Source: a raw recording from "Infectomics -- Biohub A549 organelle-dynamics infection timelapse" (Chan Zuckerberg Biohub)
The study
Live A549 human lung adenocarcinoma cells carrying a fluorescent organelle reporter are imaged in 3D over time, by light-sheet fluorescence and label-free microscopy, when uninfected or infected with Zika or dengue virus. With this marker, the record lists 12 uninfected fields (wells B1, B4) and 12 dengue fields (B2, C4).

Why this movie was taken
It is one field of that collection, given dengue virus at MOI 5, and was not chosen for what it shows. Top: TOMM20 (green, mitochondria) and an mCherry viral infection sensor (magenta). From general knowledge, not the record, such sensors are anchored in the endoplasmic reticulum and move into the nucleus once cut by the viral protease. Bottom: label-free phase of the same field, one plane. 50 frames, 28 min apart, from 4.5 to 27.37 h after infection (taking the archive's hours post perturbation as the first frame); 0.189 µm per pixel. The fluorescence is a projection that may not span the whole cell depth, shown with gamma 0.7 and fixed contrast; the brightest parts can saturate. Bleaching, drift and focus are uncorrected. Other fields of this well may overlap it.

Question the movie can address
Do sensor location, mitochondrial arrangement and cell appearance change during the recording, and if so when and in which cells?

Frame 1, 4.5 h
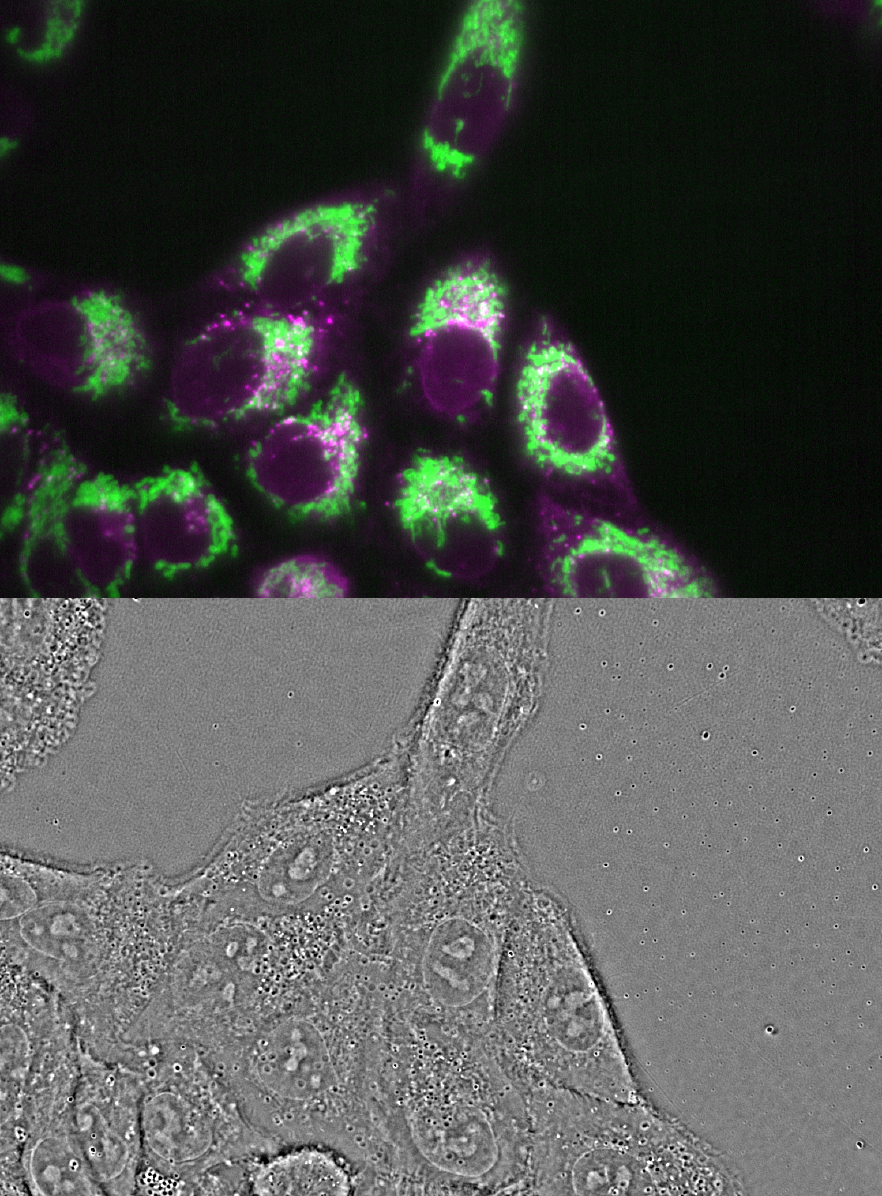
These A549 lung epithelial cells form a loose sheet with a free edge, each cell carrying TOMM20-labelled mitochondria and a sensor that waits for dengue protease. In general, dengue enters by endocytosis, releases its RNA, and has it translated at the ER into one polyprotein, which NS2B-NS3 and host proteases cut. If the sensor works as such sensors usually do, that viral cut frees mCherry from the ER to enter the nucleus. Other work also reports that dengue alters mitochondrial fusion and fission, so TOMM20 can show whether the network remodels.

At 4.5 h no cell shows clear nuclear sensor accumulation. mCherry outlines several nuclear envelopes, as expected for an ER-anchored protein, with only a dim signal over the nuclei that may come from ER above and below them. Its bright perinuclear puncta are probably lysosomes or other vesicles holding acid-resistant mCherry, not evidence of infection. Mitochondria crowd around the nucleus, often as a cap on one side, in short rods and tangled threads. Phase shows spread cells with intact nuclei, prominent nucleoli and many granules; one cell at the lower edge is rounded, perhaps for division or from poor attachment. The cells look largely healthy, and whether any is infected cannot yet be told.

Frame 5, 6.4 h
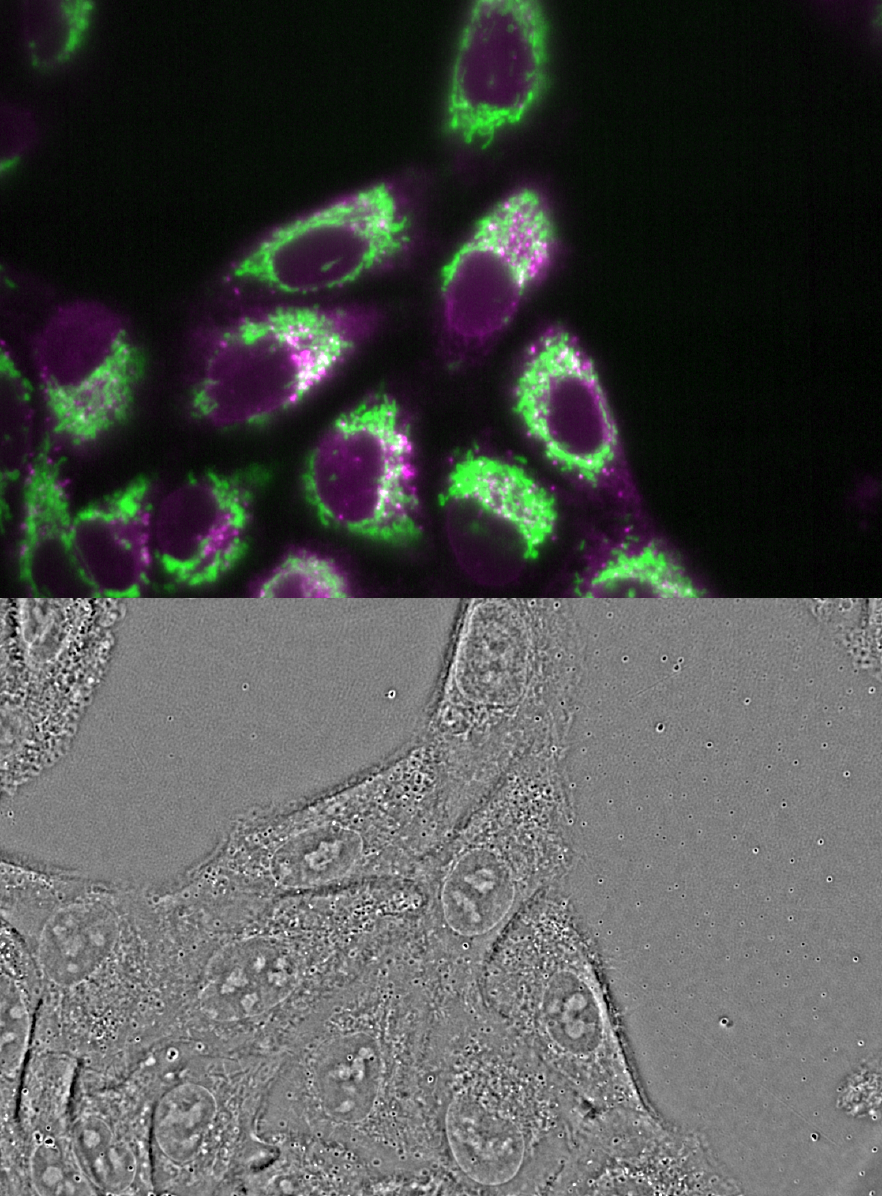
The sheet is still behaving like a healthy, motile epithelium. The cells at the free edge push lamellae into the open space: one ruffles strongly at about 5.4 h, and by 6.4 h thin cytoplasm has broadened the bridge to the upper cell. This is probably actin-driven spreading, which uninfected A549 cells also do. The cell rounded at the lower edge flattens over the same period with no division visible, so it was probably still attaching or recovering, though the field edge cuts it off.

Mitochondria move with their cells. In the cell on the upper border, the one-sided cap extends into a ring around the nucleus, and in a cell farther left the cap shifts to another side. Threads and rods persist, so the cells are repositioning the network rather than clearly fragmenting it.

Nuclear mCherry stays weak. It is unchanged in the cell moving toward the upper gap, while in the cell below the centre it has risen by about 40% since 4.5 h. Early sensor cleavage is possible there; so are overlying ER and changed focus. Infection remains unproven.

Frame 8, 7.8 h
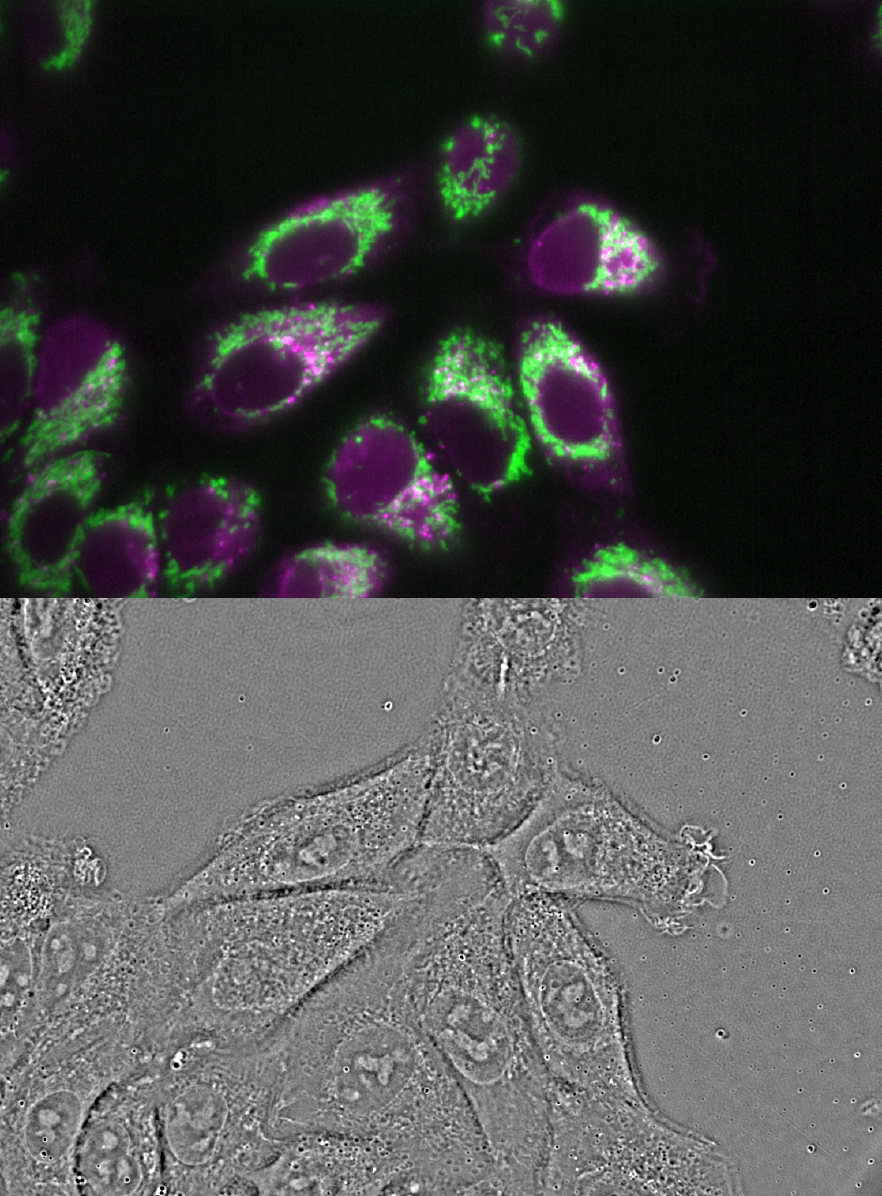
The cell at the top of the sheet divides, so at least this cell still completes the cycle about 7 h after virus was added. At 6.8 h it has rounded up around a chromosome plate, with TOMM20-labelled mitochondria spread through the cytoplasm and excluded from the plate, which helps both daughters inherit them. By 7.3 h two daughters are flattening, and at 7.8 h nuclei have re-formed; the bright streak between them is probably the midbody region. Their sparser, patchy mitochondria probably reflect mitotic partitioning and respreading rather than viral damage.

Its neighbour migrates into the open space behind a ruffling lamella, keeping mitochondria and mCherry puncta ahead of its nucleus. Its tail stretches at 7.3 h and has retracted by 7.8 h, while the cell below moves up into the vacated space.

The migrating cell keeps a diffuse mCherry haze over its nucleus that has not risen since 4.5 h. In the cell below the centre, nuclear mCherry has crept up by about two thirds, while the central cell's stays flat. That may be the first sensor cleavage, but the level is still low and overlying ER could contribute. Division does not rule out early infection.

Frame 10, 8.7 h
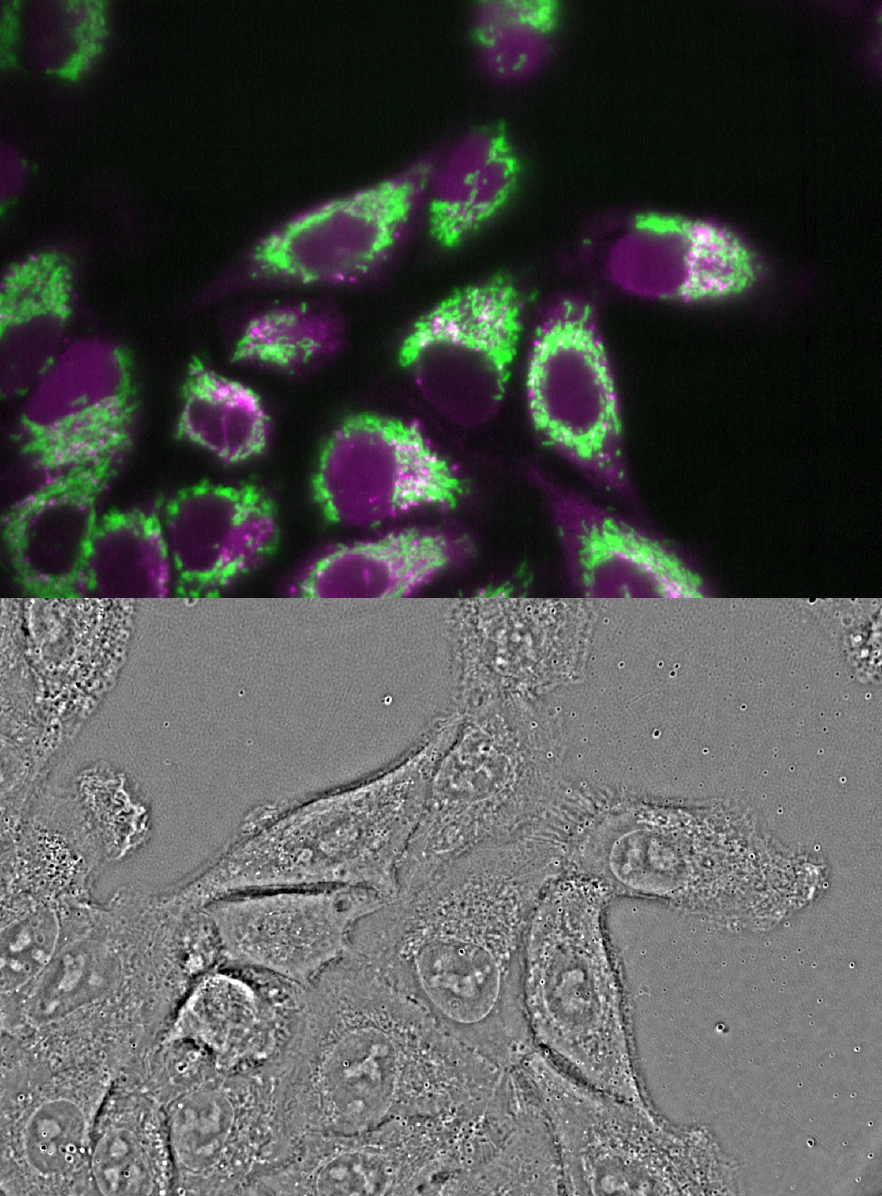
A second cell, in the left-centre of the sheet, goes through a division that goes wrong. Its nucleus has lost clear nucleoli at 7.8 h, perhaps already prophase. By 8.2 h the cell is rounded and pinched by a cleavage furrow, which an actomyosin ring normally drives. At 8.7 h the thick, compact product holds two nuclei pressed together, each outlined by mCherry as expected for ER-anchored sensor in the nuclear envelope. The flat product beside it has mitochondria and mCherry puncta but no visible nucleus. Both chromosome sets have apparently stayed on one side of the furrow. Such errors happen in A549 cells without virus, and uninfected cells here are sometimes multinucleate, so this need not be viral.

In the earlier lower daughter, mitochondria lengthen into threads lying across the nucleus at 8.2 h, then gather to one side, supporting normal recovery after mitosis.

The edge cell migrates farther out, leaving probable retraction fibres where it pulled from its neighbours. Nuclear mCherry now rises in several cells: by about a third in the edge cell since 4.5 h, and more than twofold in the cell below the centre and the elongated upper cell, while the central cell stays nearly flat. Early viral cleavage is the likeliest cause; in other work an ER-anchored dengue protease reporter also began moving into nuclei at about 8 h [PMC9640912].

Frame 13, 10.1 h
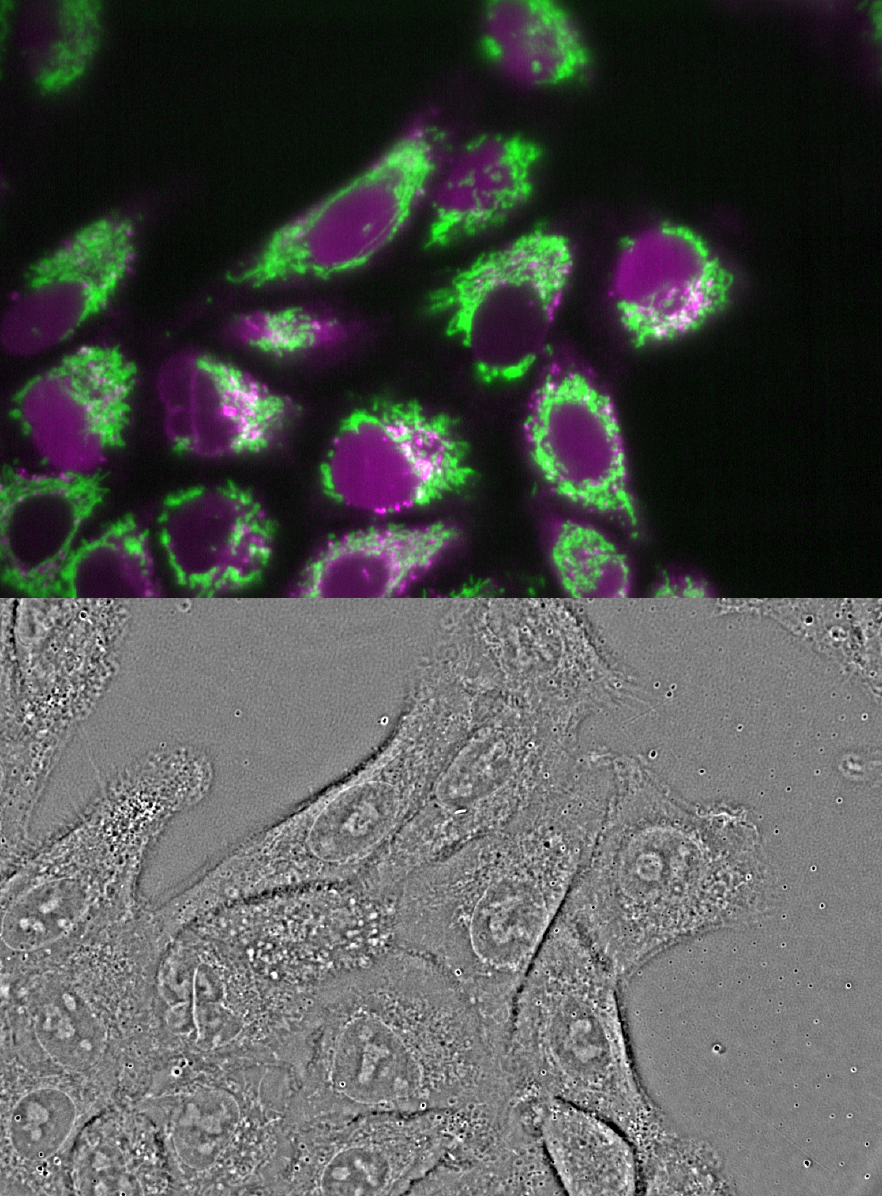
MCherry is now building up in some nuclei but not in others. In the cell below the centre of the sheet it rises over successive frames until it fills the nucleus evenly by 10.1 h, nearly four times its level at 4.5 h. The elongated upper cell's nucleus has risen about threefold and the edge cell's and right-edge cell's about twofold, while the central cell's has barely moved. That contrast argues against a field-wide intensity change. Nuclei in uninfected fields of the same experiment show no such filling, so early viral protease cleavage is the likeliest cause.

The compact binucleate product of the second division flattens and loses its strong glow, so thickness probably caused it. A mCherry-lined partition, also seen in phase, runs between its two nuclei; it is probably their apposed envelopes, still carrying ER-anchored sensor. Its flattened partner still shows no nucleus. A cell at the lower border rounds at 9.6 h and has split into two compact daughters by 10.1 h.

The edge cell stops extending outward, broadens and rejoins its neighbours, its mitochondria swinging around the nucleus. The central cell sends a mitochondrial arm past its nucleus, leaving a patch on the far side. Threads persist, so this is repositioning rather than general fragmentation.

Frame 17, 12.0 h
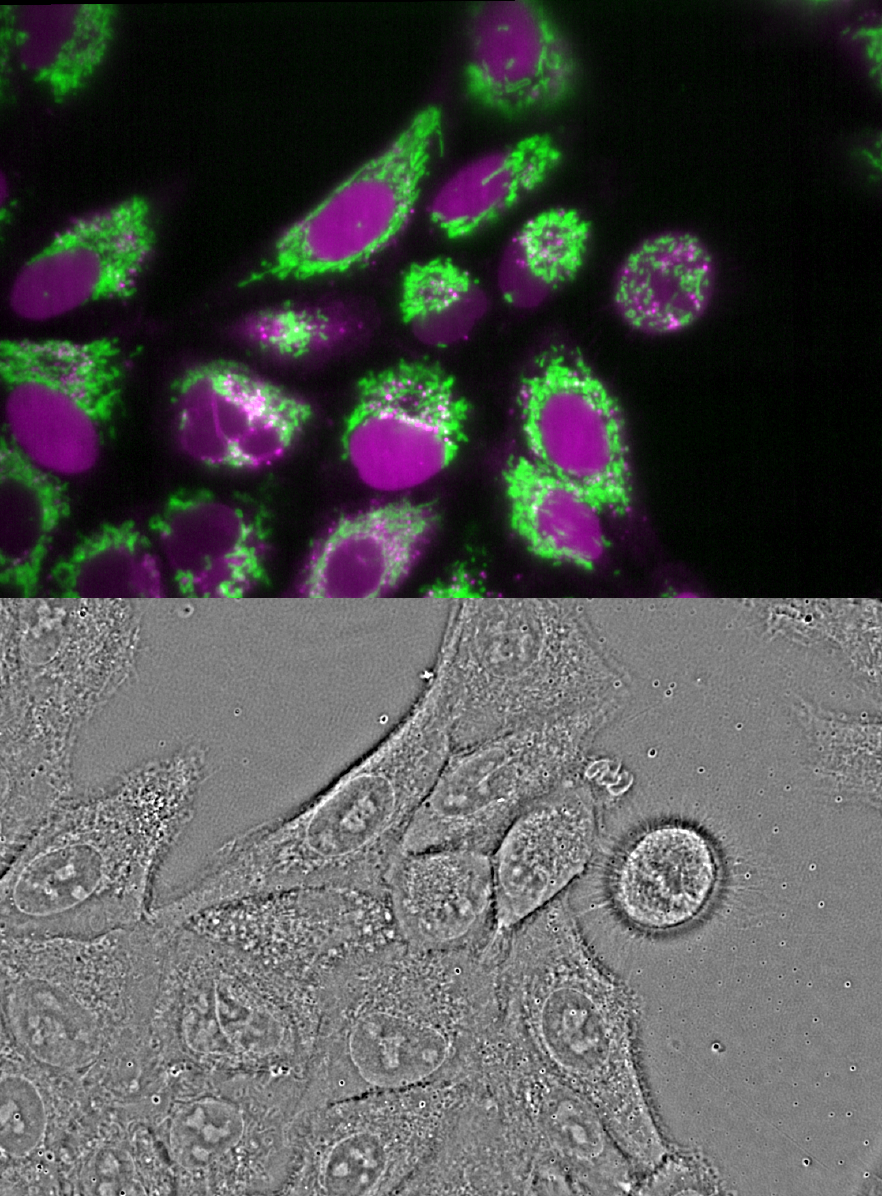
Nuclear mCherry keeps building up in a growing subset of cells, making viral cleavage of the sensor more likely. It climbs in the cell below the centre, the elongated upper cell, the cell lining the right edge and the upper daughter of the first division, while the cell at the lower left stays dim. By 11.5 h the leading nuclei are three to six times their 4.5 h level. This uneven rise is hard to explain by illumination. Nuclei in uninfected fields stay dim through the same hours, so basal release is an unlikely explanation.

The dim central cell rounds by 11.0 h, splits by 11.5 h, and its daughters are flattening at 12.0 h. Both nuclei re-form dim, so division alone does not produce a strong signal.

The edge cell, with one of the brighter nuclei, rounds for mitosis at 12.0 h, leaving radial retraction fibres. Its even nuclear signal is gone, probably because envelope breakdown diluted free mCherry through the cell. If that signal was viral cleavage, infection has not yet blocked mitotic entry. Its mitochondria scatter as short pieces, as expected in mitosis; interphase neighbours keep threads.

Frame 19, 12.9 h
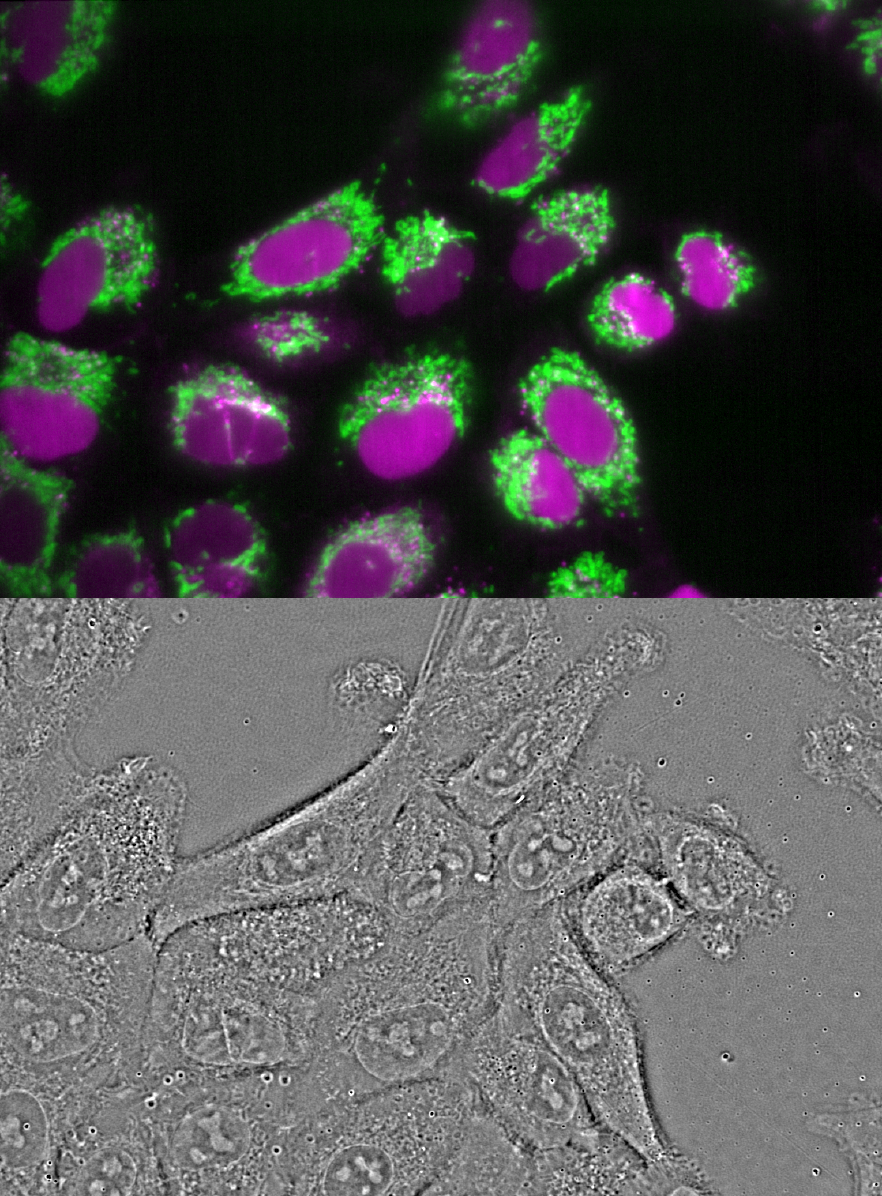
The edge cell completes mitosis, and its daughters quickly return mCherry to their nuclei. At 12.4 h the two daughters are separating and blebbing, as often happens when cortical tension is uneven during cytokinesis. Diffuse mCherry extends into the blebs, where TOMM20 is absent, so a soluble pool has spread through the cytoplasm. By 12.9 h both nuclei are bright again, supporting the earlier dilution explanation and suggesting active re-import of already released mCherry; small nuclei and compact cells probably add to the brightness. The outer daughter spreads behind ruffles while the inner one stays round.

The central cell's daughters have flattened and regained nucleoli, yet their nuclei remain dim. Daughters therefore appear to inherit their mother's sensor state. Their mother carried ER-anchored sensor, and uninfected cells here do not fill their nuclei, so its low state fits absent, late or weak infection; lower sensor expression could contribute.

In the edge cell's daughters, scattered mitochondria regather around the nuclei. Bright-nucleus interphase neighbours show no clear collapse of their networks.

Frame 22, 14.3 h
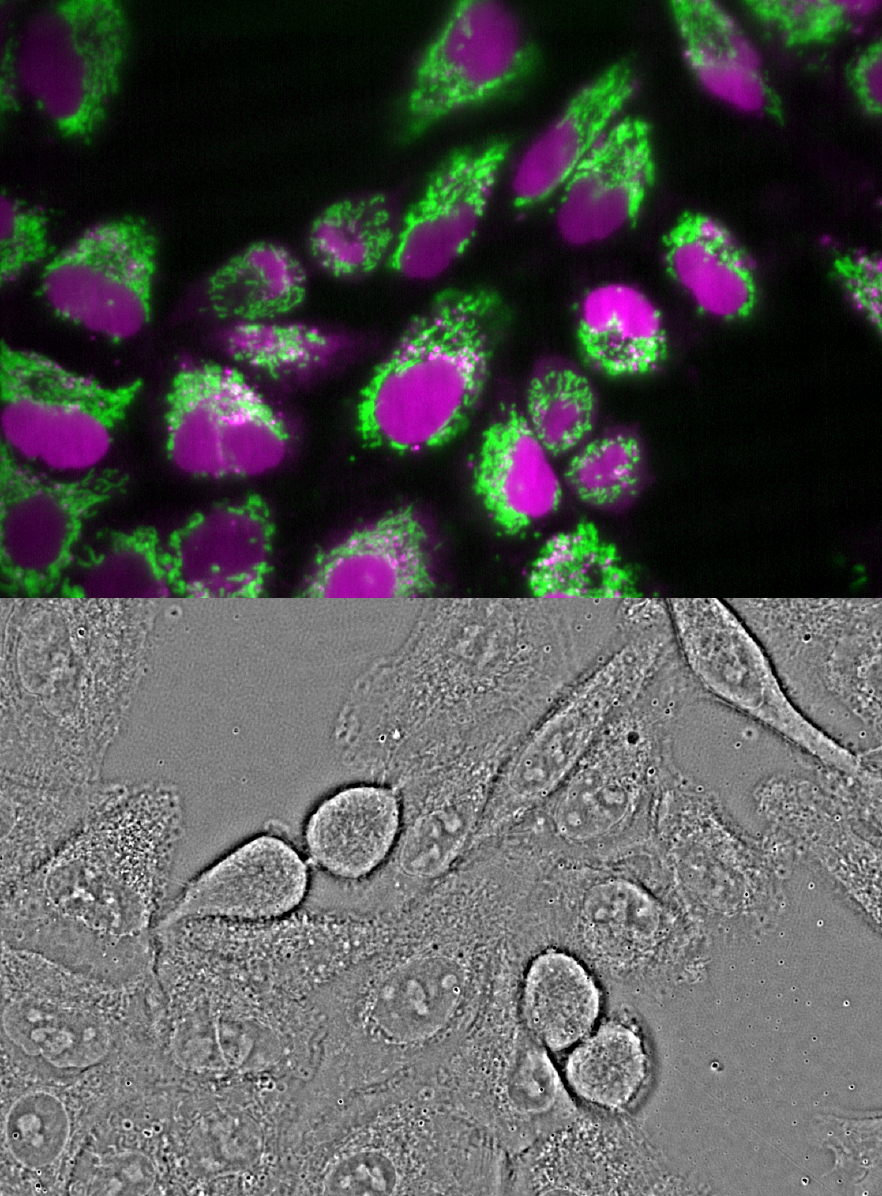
Two cells with mCherry-filled nuclei divide almost in step, so cells with a strong sensor response still complete mitosis about 14 h after virus was added. The elongated cell along the upper free edge and the cell lining the right edge are flat at 13.4 h, rounded at 13.8 h and split into paired daughters by 14.3 h. In both, the even nuclear mCherry drops within one frame at rounding, supporting dilution after envelope breakdown; it is only beginning to concentrate again. Mitochondria go from dense perinuclear networks to scattered short pieces, then surround the new nuclear regions, a mitotic change rather than evidence of viral damage.

The earlier edge cell's inner daughter flattens and regains nucleoli, yet its nucleus stays very bright, so compactness alone cannot explain that signal. The two dim nuclei, probably the central cell's daughters, now brighten modestly, so their low state was not fixed. Later or slower infection is the likelier explanation, since uninfected nuclei show no comparable rise; lower-left nuclei remain dim.

